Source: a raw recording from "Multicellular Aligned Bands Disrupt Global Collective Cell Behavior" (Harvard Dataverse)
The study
The authors confine primary pig aortic valve interstitial cells to circular collagen islands, nominally 400 µm across, microcontact-printed on polyacrylamide gels of about 20 kPa, and study how the cells organise and behave as a group.

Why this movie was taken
It is one of several 24 h time-lapses of untreated islands, collected to follow cell arrangement, movement and death over time; it was not chosen for a particular event. Cell type is inferred from the paper, as the files are unlabelled. Single panel. Grey is phase contrast. Red is the authors' overlay, inferred to be propidium iodide (nuclei of dead cells), reportedly applied at the start; its brightness is uncalibrated and changes across the whole experiment, so fading does not show recovery or clearance. There are 50 frames, inferred to be 30 min apart (about 24.5 h in all), at roughly 1 µm per pixel; no clock or scale is recorded. Culture age at the start is unknown and no stimulus is recorded. The crop follows the island, so island drift is not measurable; any black margins lie outside the camera field. Each frame's grey was divided by its median; abrupt whole-frame focus or shading changes are artefacts.

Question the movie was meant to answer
How do the cells on a confined island arrange themselves and move over about a day, and do any die, and where?

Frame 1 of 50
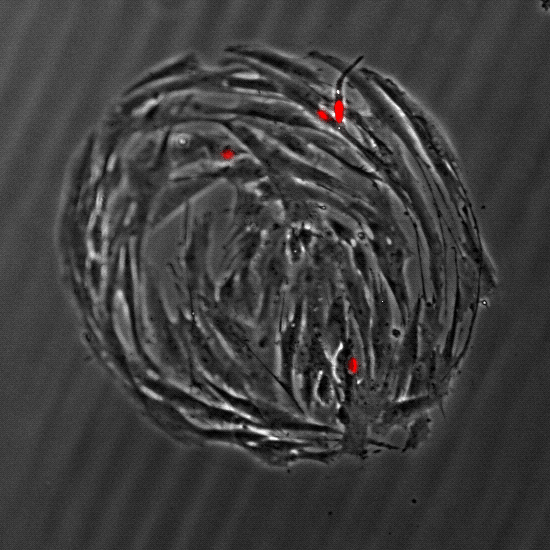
Valve interstitial cells are the fibroblast-like cells that maintain the collagen-rich matrix of the aortic valve, and they can become contractile myofibroblasts. Here they hold onto a printed collagen disc through integrins and pull on a compliant gel with actomyosin. Because the surrounding gel offers no collagen, cells at the border can neither spread outward nor leave, and elongated cells in such confinement tend to align along the edge. Cell-cell contacts should pass tension across the group, so the movie can ask whether order, movement and death depend on position.

The island is already crowded and organised, so much of its patterning preceded filming. Long spindle cells wrap the rim in closely packed, curved bundles, while the interior holds broader, flatter cells with less consistent direction. The circumferential order breaks near the lower margin, where bundles from the left meet steeply oriented interior cells beside a dark, granular, spread patch; this is probably an orientation defect, perhaps where pulling forces converge.

Four nuclei carry propidium iodide, which enters when the membrane fails: two neighbours near the upper rim, one further inside, and one close to that lower mismatch. These deaths predate the frame, and four are too few to establish a spatial pattern. A single frame cannot show movement.

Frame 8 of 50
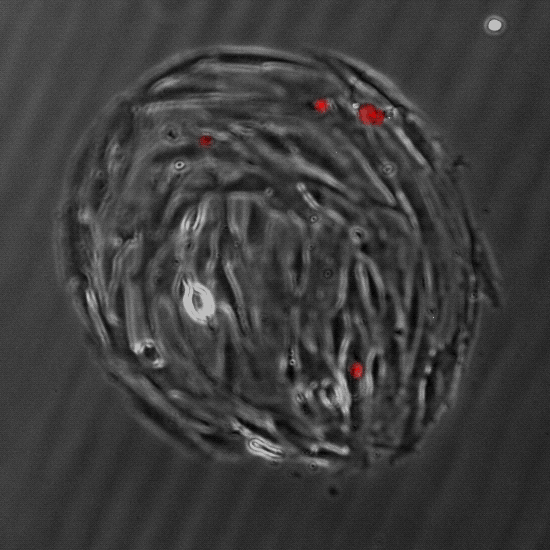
Over these 3.5 h, living cells keep rearranging within a stable border, and several round up. Beside the lower mismatch, a cell becomes bright and thick, then two-lobed within about 30 min, and this bright body is gone by the current frame. That speed suggests mitotic rounding and division, though saturated grey hides any chromosomes or furrow, and contraction or partial detachment could look similar. A second cell has rounded in the left interior. Neither takes up propidium iodide, so rounding here is not evidence of death.

The same four dead nuclei remain, with no new ones. Neighbours probably carry them passively: the larger upper-rim nucleus moves about 35 µm clockwise, the inner one about 25 µm, mostly outward toward the upper-left rim, and the other two barely move. Cells therefore slide locally rather than rotating as one sheet. Spindles now close the notched upper rim into a smoother arc, while interior cells appear more parallel and cross the disc beneath it, although softer focus limits comparison of fine outlines.

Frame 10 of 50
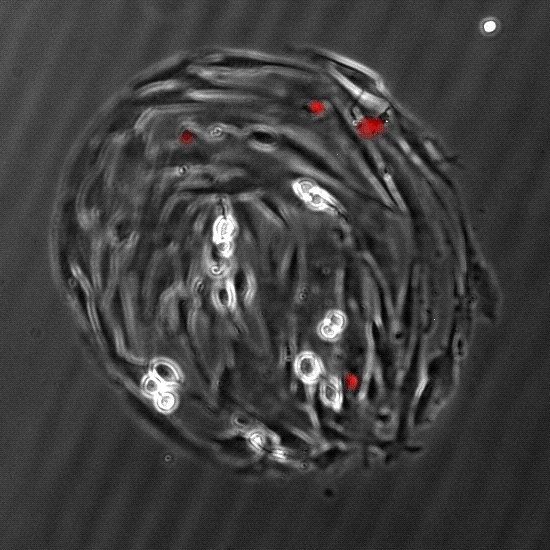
Several interior cells change shape within this hour, giving up their spread form much faster than the group rearranges. The cell rounded earlier becomes more compact, still tethered by a thin process, and half an hour later a column of smaller rounded bodies lies along its line; its identity is lost in that step. Two swollen spindles, one beneath the upper arc and one above the lower dead nucleus, become paired bodies. A third rounded cell appears nearby, and a trio beside the lower-left rim bundles.

The pairs most likely are daughters near cytokinesis: focal adhesions loosen and cortical actomyosin rounds the cell before it splits. Chromosomes are unseen, so contraction, detachment or early apoptosis remain possible, especially for the irregular column and trio. Sharper contrast exaggerates the change.

No new nucleus takes up propidium iodide, although early apoptotic cells also exclude it. The inner dead nucleus is carried about 15 µm further outward and counterclockwise and the large one about 10 µm clockwise along the rim, supporting local sliding.

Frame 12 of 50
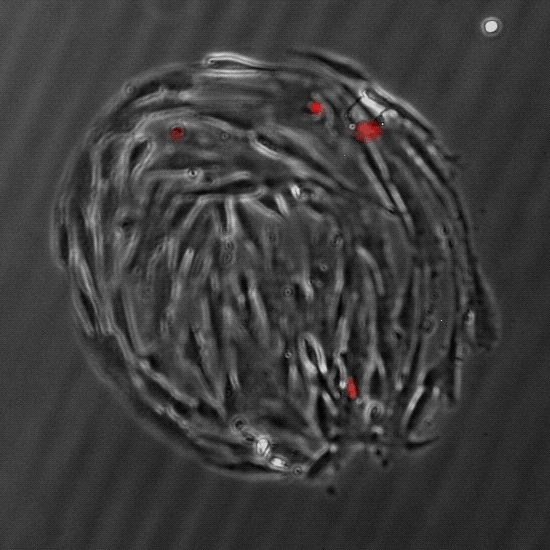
Most of the rounded cells have spread again or left the island, and the spreading seems to dominate. Beside the lower dead nucleus, the single round cell and its swollen neighbour become a cluster of two-lobed bodies within 30 min. By the current frame an oval cell and slender spindles occupy that place. This sequence of rounding, doubling and flattening strengthens the case for division, with daughters rebuilding adhesions and aligning with their neighbours. The earlier column is replaced by a two-lobed body slightly lower, perhaps another division, which is also gone half an hour later. The lower-left trio disappears even sooner, leaving elongated cells; detachment remains possible.

A cell at the upper-right rim rounds briefly and is elongated again by the next frame, so rounding is not confined to the interior. No new nucleus takes up propidium iodide. The lower dead nucleus becomes elongated, probably squeezed or sheared by its neighbours, while the inner one is carried about 13 µm further toward the upper-left rim.

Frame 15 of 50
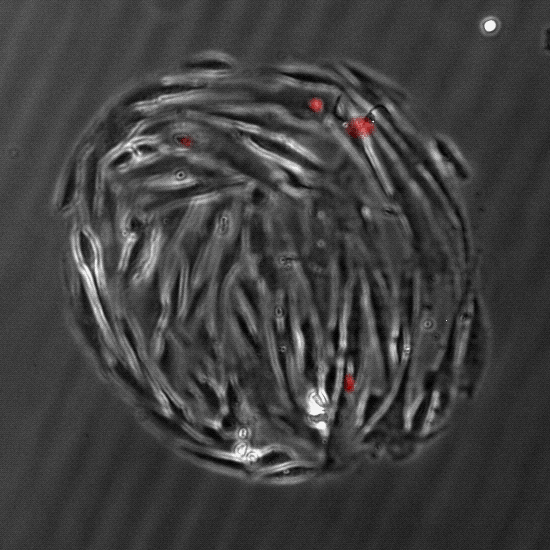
Division now has its clearest evidence: beneath the upper-left arc, an elongated cell rounds completely within 30 min, becomes a paired, lobed body by the next frame, and by the current frame two flattened cells sit side by side there. They probably are sister cells rebuilding adhesions within the arc's orientation, though chromosomes remain unresolved. At the upper rim, another spindle rounds into a two-lobed body and is replaced by elongated cells equally fast, so probable divisions include the border. Near the lower dead nucleus, a cell shortens, rounds and is now lobed; its outcome is undecided.

The small, compact bodies at the lower-left rim behave differently, persisting throughout without spreading. They lie about 100 µm along the rim from the vanished trio, where a rim cell had thickened earlier, so they may be its blebs or fragments, or loosely attached cells.

No new nucleus takes up propidium iodide. The inner dead nucleus moves about 15 µm back toward the island centre, suggesting fluctuating local sliding, while the upper arc still meets steep interior cells at a sharp orientation boundary.

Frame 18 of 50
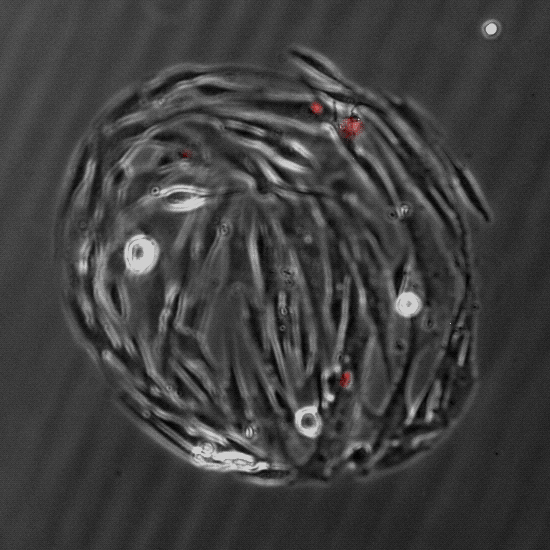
Cell divisions probably accelerate across rim and interior. Cells on the upper-left and left rim round within 30 min, double half an hour later, and leave elongated cells by now. Their paired stages lie along the rim, suggesting that confinement and adhesion orient the mitotic axis, so daughters could rejoin the circumferential bundles. A rounded cell beneath the upper arc is also replaced by spindles, while one on the lower-left rim is elongating. A left-interior spindle takes about an hour to become a compact sphere, and new round cells appear in the right interior and near the lower mismatch.

The undecided cell near the lower dead nucleus collapses to small, bright beads that persist, making fragmentation or failed spreading plausible alongside division. Still, no new nucleus takes up propidium iodide.

Along the right rim, an outer spindle advances clockwise roughly 35 µm, while the large dead nucleus drifts slightly counterclockwise, again favouring local sliding over whole-island rotation.

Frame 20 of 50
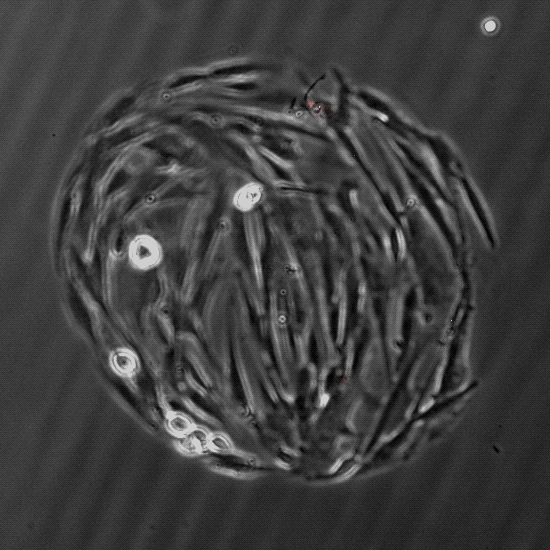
Divisions probably continue, but while some cells respread others stay round. The rounded right-interior cell is replaced by spindles within 30 min and the one at the lower mismatch by a pair of elongated bodies, both fitting division and readhesion. The swollen spindle beneath the arc becomes two-lobed as fast; by now a rounded body sits about 50 µm away, along its former thin process. It may have been pulled along that tether, or another cell may have rounded there as the pair flattened. The left-interior sphere has not split in an hour, so mitotic delay or weak adhesion is possible. On the lower-left rim the bright mass resolves into a rounded cluster, with another cell newly round further up.

The upper rim is loosening: a notch reopens as the large dead nucleus is carried roughly 30 µm counterclockwise to its smaller neighbour, while the right-rim spindle advances about 30 µm clockwise, again local shear. No new nucleus takes up propidium iodide; its dimming is uncalibrated.

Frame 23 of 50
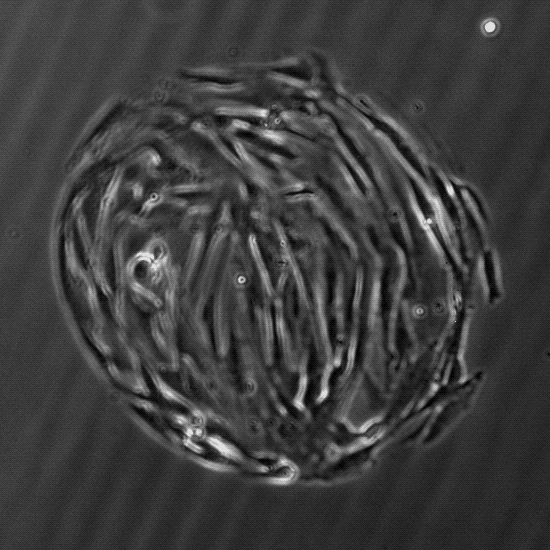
Both ordinary and irregular division-like behaviour continue. On the lower-left rim, the newly round cell becomes two equal lobes along the border within 30 min and elongated cells by the next frame, so rim-oriented division is likely. The neighbouring cluster shrinks to a few small beads as bright spindles extend there, so at least part of it was probably respreading.

The delayed left-interior sphere instead becomes a lumpy, many-lobed mass, stays compact another half hour, then gives way to curved processes around a dark hollow. Difficult cytokinesis with blebbing before respreading fits best, but apoptotic blebbing remains possible. The round cell beneath the arc persists for an hour, then disappears without a visible pair; it may have spread or detached.

No propidium iodide is now visible even at the old corpses, so its absence no longer argues against new death. The right-rim spindle tip keeps advancing clockwise, while steep interior cells still end at the lower mismatch.

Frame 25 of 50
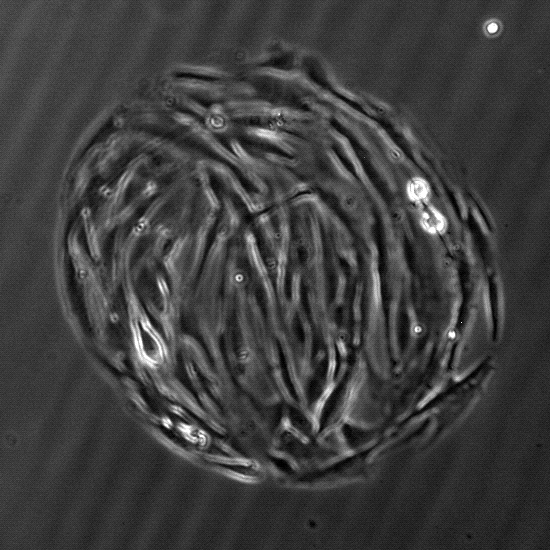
Division probably continues along the right rim: a bright spindle thickens within 30 min and becomes two rounded lobes by now, aligned with the neighbouring bundles. This again suggests that confinement and adhesion orient the mitotic axis, though chromosomes remain unresolved. The irregular left-interior cell loses its hollow, bright form and slender spindles occupy its place, making respreading more likely, although loss of some material is not excluded. Further down, another cell has swollen into a teardrop; it may be entering mitosis or contracting. The lower-left rim cluster remains compact and irregular.

At the lower mismatch, steep interior cells push their tips roughly 25 µm farther into the granular patch, where they converge into a V. This supports an orientation defect, but traction is not measured. The right-rim spindle tip advances about 40 µm clockwise, narrowing the gap to the lower-right bundle, and the hooked tip at the bottom also retreats clockwise. Death remains unresolved without visible propidium iodide.

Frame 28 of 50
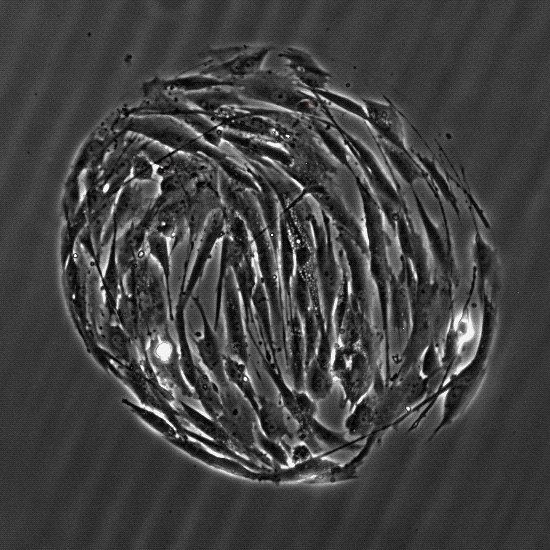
The interior is probably relaxing part of its convergence at the lower mismatch: the V-shaped tips persist for an hour, then by the current frame they are blunter and withdrawn, with a bare gap below. Lost adhesion under actomyosin tension would fit. A neighbouring cell broadens around bright clefts as this happens. Along the right rim, the outer spindle and lower-right bundle have closed their gap, restoring continuous edge alignment.

The right-rim pair is replaced by flat spindles within 30 min, supporting division. The teardrop cell rounds, becomes irregular, and is now a compact sphere, so mitosis, contraction or detachment remain possible. Another cell has just rounded near the closed gap, still trailing a process. The lower-left cluster has given way to spindles.

A central cell carries bright granules flanking its nucleus, probably lipid droplets or vacuoles; sharper focus may only have revealed them. Faint propidium iodide reappears at the upper rim and near the other old corpses. Sister islands lose and regain the signal at the same time, so its absence was a shared imaging change, not clearance; no new dead nucleus is evident.

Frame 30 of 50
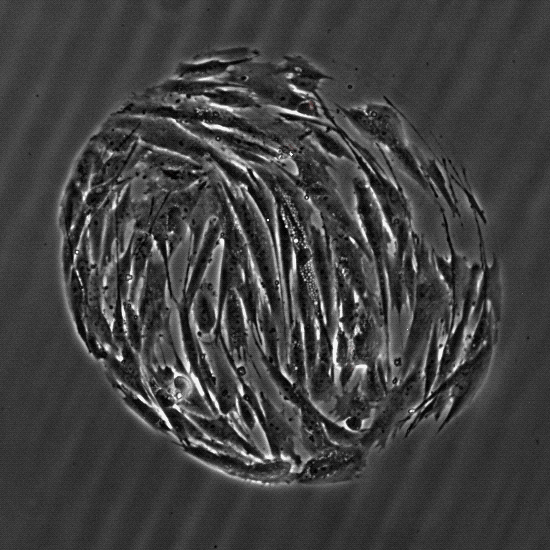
A left-interior cell may now be dying. The former teardrop cell goes from a compact, refractile sphere to a ringed body within 30 min, then to a pale, blister-like form about 40 µm further toward the lower margin. Losing refractility without recovering a spindle suggests that the membrane has swollen and the contents have leaked out. Respreading around a large bleb or vacuole is still possible, because the site shows no propidium iodide and the dye may be depleted.

By contrast, the round cell near the right-rim closure is replaced by slender spindles within 30 min, so it respread and possibly divided.

At the lower mismatch, a cell holding a dark round body fans broad lamellae across the bare gap, refilling it within an hour, while a granular neighbour spreads along the outer edge below it. Meanwhile the upper-right rim opens: interior spindles draw away from the thin outer strands and the notch deepens, probably as adhesions yield to contraction. The granules beside the central nucleus persist, making a passing focus effect unlikely.

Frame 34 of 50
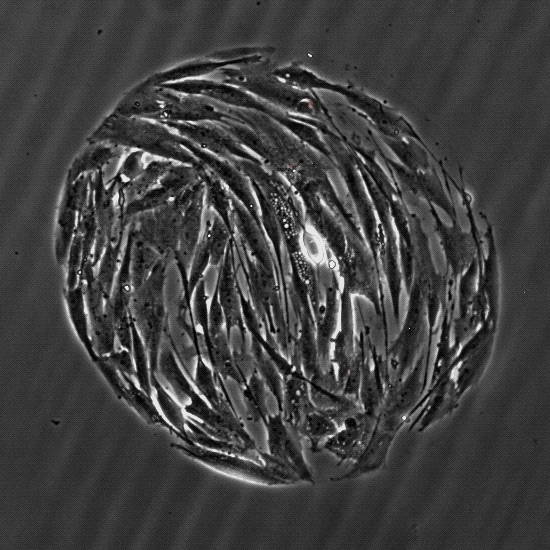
The island repairs one edge while another opens. Spindles extend along the upper-right rim, filling much of its notch over the first 1.5 h and restoring a nearly continuous arc. At the lower mismatch, the granular cell that had lined the outer edge withdraws inward, first losing its outer margin and then compacting beside the dark round body, so a cleft separates the flanking tips. Lost adhesion under converging tension would explain it, though traction is not measured.

A spindle beside the granule-bearing central cell rounds within the last 30 min, still tethered, probably entering mitosis; contraction is possible. Cells beneath the upper-left arc also pull apart, leaving bright-edged clefts.

The blister-like cell becomes a dark, vesicle-rich patch within 30 min, then spindles occupy the site. Respreading now competes strongly with my suggestion of death. Faint propidium iodide specks in the lower interior may come from the old corpse and do not establish a new one.

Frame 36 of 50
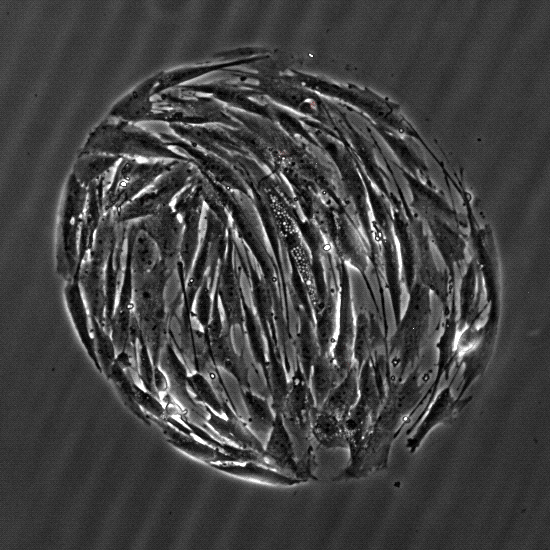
Cell division probably continues in two places while tension reshapes the lower edge. Beneath the upper-left arc, bright paired bodies appear within 30 min and give way to spindles by now; the clefts I attributed to cells pulling apart may partly have been this cell retracting before mitosis. Another pair near the lower-left rim is replaced as quickly by elongated cells, with some small rounded bodies left behind. The cell beside the granule-bearing one flattens into spindles within 30 min, so any paired stage was missed and simple respreading remains possible. A cell has just thickened at the right rim.

At the lower mismatch, a long oblique spindle shortens into a thick bar, then is lost among broader cells, suggesting release of an end under contraction. The cleft widens into a smooth arch between two anchored flanks, as expected where actomyosin tension spans an unattached edge. The lower-right bundle advances clockwise. Faint propidium iodide identifies no clear new death.

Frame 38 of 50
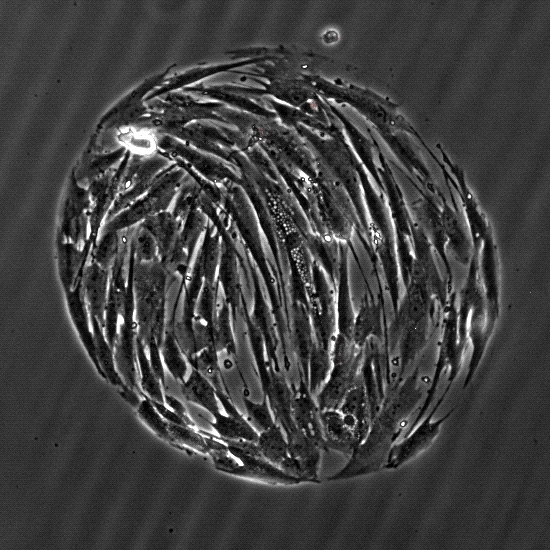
The lower rim is closing as cells from both sides re-establish an edge. A thin strand bridges the arch within 30 min, and by now the flanks' tapered tips almost meet, leaving a small enclosed gap. The lower-right bundle slides about 25 µm clockwise to reach the right flank. Crawling along the collagen border, helped by tension in the bridging strand, would explain this; neither force is measured.

At the right rim, the thickened cell becomes two separate rounded bodies along the edge, then spindles by now, a further probable rim-oriented division. Beneath the upper-left arc, a broad spindle thickens within 30 min, then compacts into a highly refractile body with small irregular lobes; mitotic rounding is likely, but blebbing before death is possible.

A dead remnant deeper beneath the upper rim, probably shed from the corpses there, shifts about 30 µm outward and counterclockwise while the one at the rim barely moves, again showing local sliding. A round body now sits outside the island with a trace of propidium iodide at its edge, possibly a dead loose cell of unknown origin.

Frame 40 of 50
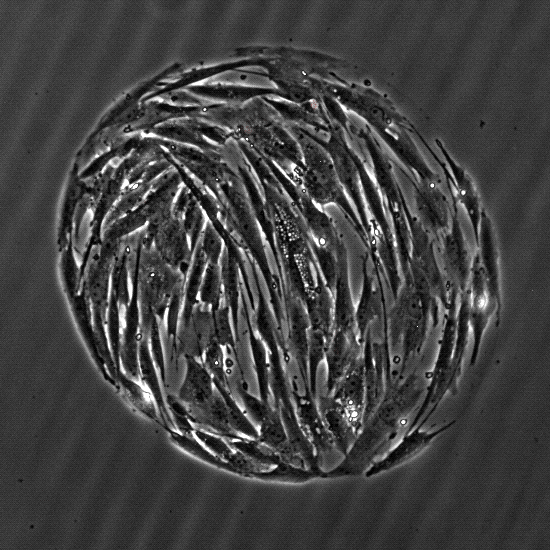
The rounded cell beneath the upper-left arc has probably flattened again. It stays compact and highly refractile for 30 min, losing some of its lobes, then slender spindles occupy its place. This favours mitosis or temporary contraction over death, but no separated pair appears, and detachment is possible. Other cells have just thickened at the right and lower-left rim, perhaps entering mitosis.

At the lower rim, the flanks join within 30 min and their bridge then broadens, enclosing a shrinking gap. The lower-right bundle advances about 25 µm further clockwise, but pulls away from the right-rim spindles, so closing one gap opens another, as expected if contractile cells redistribute around a fixed border.

The dark round body at the mismatch gives way to a cluster of bright granules within the last 30 min. Vacuole breakup or early cell death could explain this, though focus may contribute, and no propidium iodide appears there. The dead remnant beneath the upper rim drifts about 15 µm counterclockwise while the one at the rim stays put.

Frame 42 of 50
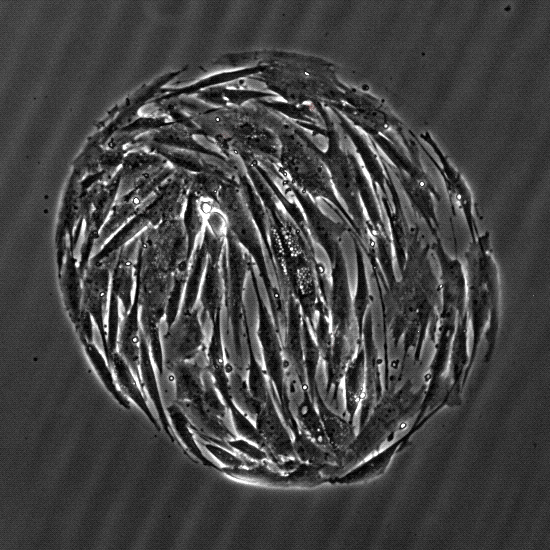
A long interior spindle gives up its spread shape and probably tries to divide, while the lower edge seals. The spindle, lying obliquely beneath the upper-left arc, becomes a smooth refractile sphere within 30 min, trailing a thin beaded process that is probably a retraction fibre. By now a small bright body sits beside a larger, hollow, blister-like one. Unequal daughters flattening at different rates, or blebbing during cytokinesis, could explain this, but so could early death; no propidium iodide appears there, which is inconclusive.

The thickened cells at the right and lower-left rim flatten within 30 min, so any paired stage was missed.

At the bottom, the enclosed gap shrinks, then closes, as the lower-right bundle's leading end advances about 35 µm clockwise and its trailing end rejoins the right-rim spindles. Meanwhile, the lower-left rim frays into separate tapered tips, again trading one gap for another. The mismatch granules become fewer without clear collapse, weakening the case for death there.

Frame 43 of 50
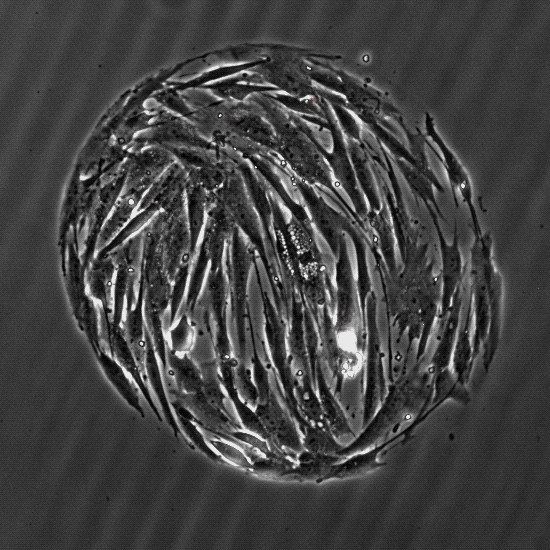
A cell in the lower-right interior abruptly gives up its spread form and probably enters mitosis or begins to die. Within 30 min it becomes a smooth, highly refractile body beside a smaller mass with irregular lobes. It is probably the cell that held the mismatch granules: a dark granular spindle is gone from just below, and the mass contains similar granules. Unequal daughters with blebbing cortices would fit, but so would apoptotic fragmentation. Propidium iodide is barely detectable just above it; similarly faint specks were there before the rounding, so they do not establish new death.

The hollow, blister-like pair beneath the upper-left arc has meanwhile given way to slender spindles, favouring respreading, perhaps after division, over death. Detachment is still possible because the bodies' identity is lost. In the lower-left interior, another cell forms a dark teardrop with a bright margin, probably retracting as adhesions release.

The lower edge stays sealed, whereas the tapered lower-left tips remain separate and an outer strand still stands apart at the upper-right rim. Edge continuity is therefore regained only locally.

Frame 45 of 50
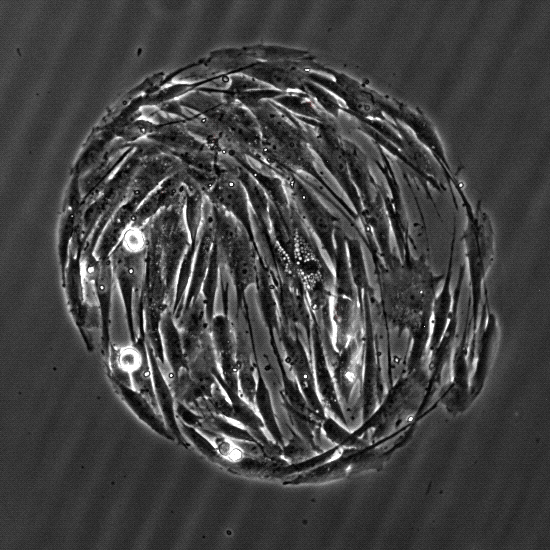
Division probably continues at several sites. The left-interior teardrop becomes two touching, rounded bodies within 30 min, and by now two blunt, elongated cells flank that site. They may be sisters respreading apart, so the retraction I described was probably mitotic rounding.

The lower-right interior cell first becomes one irregular, hollow mass, then bright-edged spindles occupy its place, leaving a small bright remnant. Respreading now seems likelier than death, but faint propidium iodide just above, near the earlier specks, does not settle it. A lower-left rim cell rounds within 30 min and is now a pale body beside a smaller bright one, from unequal flattening of daughters or from blebbing. Two left-side cells have just rounded, the lower one still tethered.

Upper-right spindles rejoin the outer strand, closing the rim while bare space remains inside it. At the lower right, a blunt cell bulges outward beside a deepening notch, and the bottom bundle's tip advances clockwise, so edge repair stays local.

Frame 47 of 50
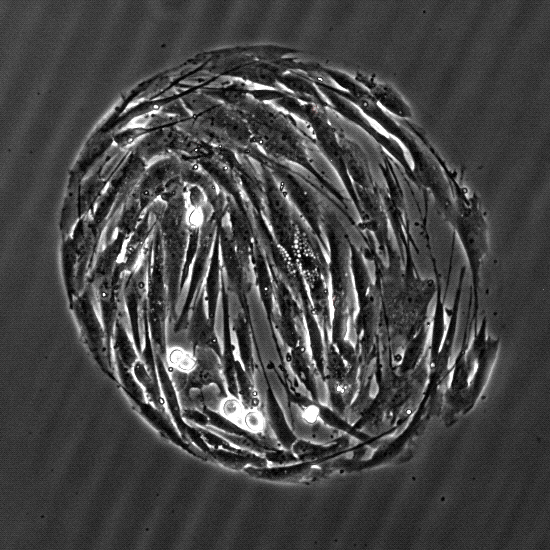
Probable divisions now cluster near the lower mismatch. A left-interior spindle rounds into a smooth oval within 30 min and is now two touching lobes. Nearer the bottom, a dark cell retracts with bright margins, and a separated, equal-sized pair now lies beside its former place, probably its daughters. A third cell, to the right of them, has just become a compact bright body, its fate open. Local timing may be coincidence, but retraction of these cells leaves pale, thinly covered space.

The tethered left-side cell divides into two bodies within 30 min, and by now elongated cells occupy the site, as expected of respreading daughters. The upper round cell shrinks, then gives way to spindles without a clear pair. Beneath the arc, a newly rounded cell becomes a bright body beside a hollow one, so uneven division or blebbing death remains possible. No new propidium iodide appears.

The bottom bundle's tip advances about 40 µm clockwise and the lower-left rim closes, while the lower-right notch persists.

